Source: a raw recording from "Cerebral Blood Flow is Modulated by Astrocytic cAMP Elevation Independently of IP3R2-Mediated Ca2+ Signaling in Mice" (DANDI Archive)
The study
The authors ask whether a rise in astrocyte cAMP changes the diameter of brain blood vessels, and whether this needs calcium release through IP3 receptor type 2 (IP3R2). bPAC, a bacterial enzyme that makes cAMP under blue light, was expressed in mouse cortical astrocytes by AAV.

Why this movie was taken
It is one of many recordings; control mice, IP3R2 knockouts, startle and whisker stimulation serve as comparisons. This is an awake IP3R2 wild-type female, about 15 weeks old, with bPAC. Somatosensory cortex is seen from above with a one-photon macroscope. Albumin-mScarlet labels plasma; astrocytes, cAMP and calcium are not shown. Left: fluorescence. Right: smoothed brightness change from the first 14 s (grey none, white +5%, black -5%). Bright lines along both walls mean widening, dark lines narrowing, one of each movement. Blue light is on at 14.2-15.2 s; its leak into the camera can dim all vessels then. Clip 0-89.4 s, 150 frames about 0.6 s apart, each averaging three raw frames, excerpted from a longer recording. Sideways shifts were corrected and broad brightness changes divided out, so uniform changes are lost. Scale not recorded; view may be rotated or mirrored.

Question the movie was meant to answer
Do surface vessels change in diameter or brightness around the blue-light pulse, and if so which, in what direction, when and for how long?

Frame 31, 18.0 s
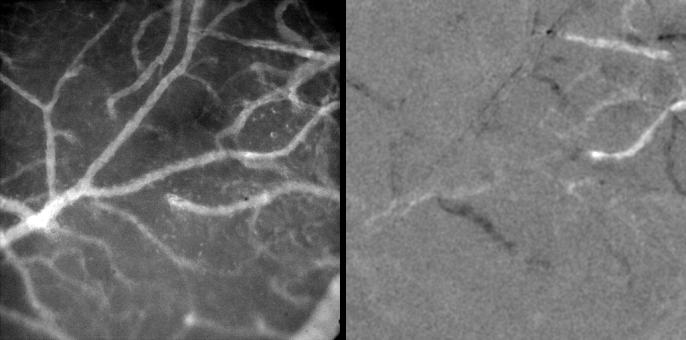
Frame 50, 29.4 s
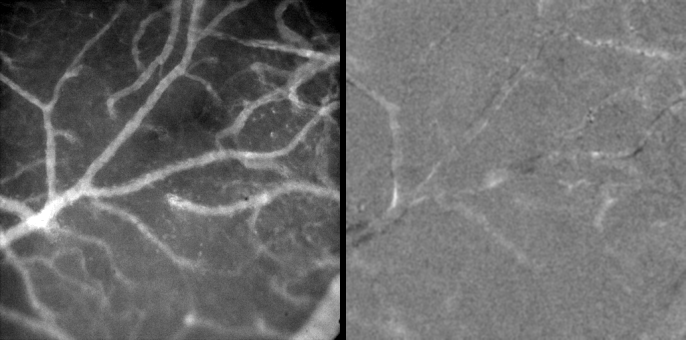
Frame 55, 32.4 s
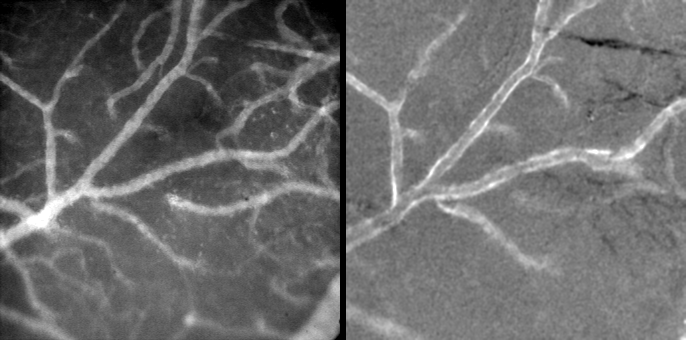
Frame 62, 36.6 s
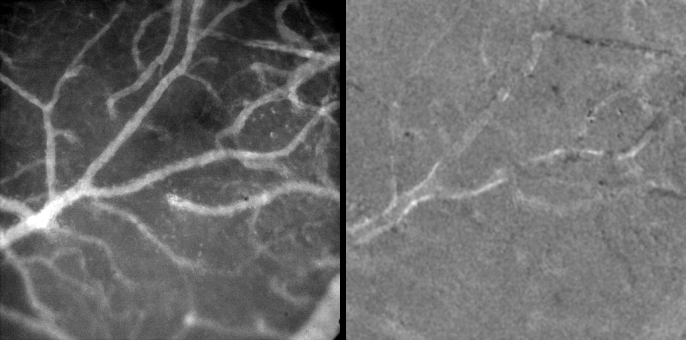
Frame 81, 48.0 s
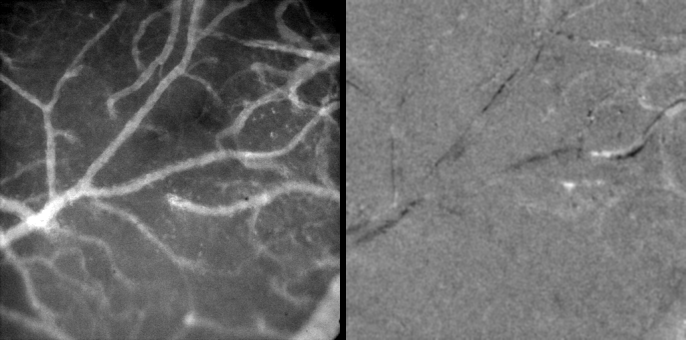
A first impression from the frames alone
A pial segment fills with a sharply bounded bright stream that stops at a fixed point, like a collateral watershed made visible by plasma content. Seen: full-width brightness ends abruptly at the bend at 17.4-18.0, 63.6 and 85.2-86.4 s, while the limb just before the bend shows only paired bright walls or is near baseline. The adjoining branch brightens too. At 42-53, 58.2 and 73.8-81.6 s the brightness is a stripe along one wall, beside a dark stripe at several of these times. At 84.0 s a blunt bright stub enters from the far junction, and by 85.2 s brightness reaches the bend. Blunt ends inside the segment also appear at 22.8 and 76.8-78.6 s. Established: artery-to-artery collaterals on the mouse cortex join neighbouring arterial territories, and flow in them can be slow or change direction. Inference: two supplies with different red-cell content meet at the bend and leave by the adjoining branch, with the balance changing second by second. A front that can be followed at 0.6 s per frame suggests slow net flow. Widening alone should not give a sharp step at one point.

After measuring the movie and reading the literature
Artery stretch brightens only beyond one fork
In 3 of 6 spontaneous or light-timed widenings of one brain-surface artery in one mouse, the labelled plasma beyond a fork became much brighter than the equally widened vessel before it, which suggests, but does not prove, a brief change in how many red cells that stretch carries.

What could not be tested comes first. Flow direction, red-cell content and red-cell speed were not measured, raw 5 Hz frames were not available, and the same vessel was not seen in another movie. The cause is therefore open.

Plasma is labelled, so an arterial segment can brighten because it widens or because its blood carries fewer red cells. I straightened one limb from the trunk, through the bend, to the frame edge and followed its brightest ridge, so that movement would not count. The trunk widened by more than 10% in six episodes longer than one frame. In three of six, everything beyond the bend brightened by 50-95% of its background-subtracted level while the trunk gained 10-16%. The step reached 61-64 in those and 17-23 in the other three, although trunk widening was similar, 18-21% against 20-26%. The limb and trunk widened together. A weaker gain appeared at about 45-54 s with no widening. Shifting or blurring the baseline image gives under 6, and three other arterial limbs show no step. Averaging three raw frames cannot hold a step across 3-5 frames, and dividing by broad brightness should not create an edge inside one vessel.

Three details of the first reading fail. No slow front is seen: half-rise times along the limb agree within 0.1-0.35 s, without a consistent direction, though a front faster than the 0.6 s frame would be missed. The blunt ends are a fixed notch. The wall stripes are mostly sideways displacement plus a full-width gain.

A change in plasma content of the limb is the likeliest reading (about 80%), but its form is not settled. Unequal sharing of red cells at a diverging fork is established in microchannels and suits the narrowing beyond the fork. It predicts an unchanged or dimmer sister branch. In raw means the branch looks unchanged, but after correcting for width it is slightly brighter in all three events. This goes against simple plasma skimming and gives some support to the first reader's meeting of two supplies. It is small, and near the limb blur may add to it. Pial collaterals with low baseline flow that reverse after occlusion are known.

One of three strong events follows the light pulse and two do not. A screen that finds this segment finds no comparable one in five other movies. The source paper was not available to read. The observation is robust in one vessel of one mouse and is a caution for reading diameter from plasma brightness. Two-photon line scans on both sides of the fork would decide.

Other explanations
(b) Two arterial supplies meeting at the fork (first reader), about 35%. For: fixed step at a junction; brightness reaches the far frame edge; small width-corrected excess in the adjoining branch, 1.8-2.9 sd near and 1.0-2.6 sd far. Against: that excess is small beside the limb's, blur from the limb may add to the near part, and no front or consistent filling direction was found. The far supply was not traced. 
(c) Red-cell arrangement, speed or optical depth changing brightness at constant haematocrit, about 15%. Not excluded by one-photon images. 
(d) Dilation alone, under 3%: equal widening, steps 61-64 versus 17-23. 
(e) Motion, focus or processing, about 5%: nulls under 6. Motion does explain most of the stripes. 
(f) Blue light or cAMP: 1 of 3 strong events follows the pulse, 2 do not, so the pulse is not required; one event cannot show whether it contributed.

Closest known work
Nearest for (a): PMC4065105 (opened), microchannel forks: unequal red-cell sharing, a critical flow ratio below which no red cells enter a daughter, skewed profiles. Same idea; in vitro. PMC7571285 (opened), in vitro networks: red cells generally enter the high-flow branch, one daughter can be red-cell-free, reverse sharing also occurs. 
Nearest for (b): PMC7067739 (opened), rat pial collaterals with absent or low flow before, and reversed flow after, artery occlusion; velocity measured, not plasma content. 
Same preparation: PMC10487464 (opened), awake mice, albumin-mScarlet, thinned skull; the passages read concern diameter only. 
PMC4552763 and PMC6277127: not opened, abstracts only. 
Left as new: a brightness step at one living pial fork, in an unoccluded awake mouse, appearing in some dilations and not in others of equal size. The mechanism itself would not be new.

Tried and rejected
- Slow travelling front: not found. 
- Moving blunt ends: fixed notch. 
- Side-by-side streams: shift plus gain fits most of the stripe. 
- Dilation-only: fails width matching. 
- Shift, blur, sharpening: fail. 
- Upper-right vessel as a second example: its dimming follows trunk width (r=-0.56), not the step (r=-0.13). 
- My own first reading that the branch has no excess: withdrawn, since width correction gives a small one.
- Averaging and excerpting: each frame averages three raw frames, which can hide a fast front but cannot hold a step over 3-5 successive frames. Division by broad brightness removes uniform changes; a smooth field should not make a step over about 14 px confined to a vessel (inference). The 90 s excerpt limits the count to 6 dilations. 
- One-photon depth blur can mix vessels lying over each other, not excluded at the bend.

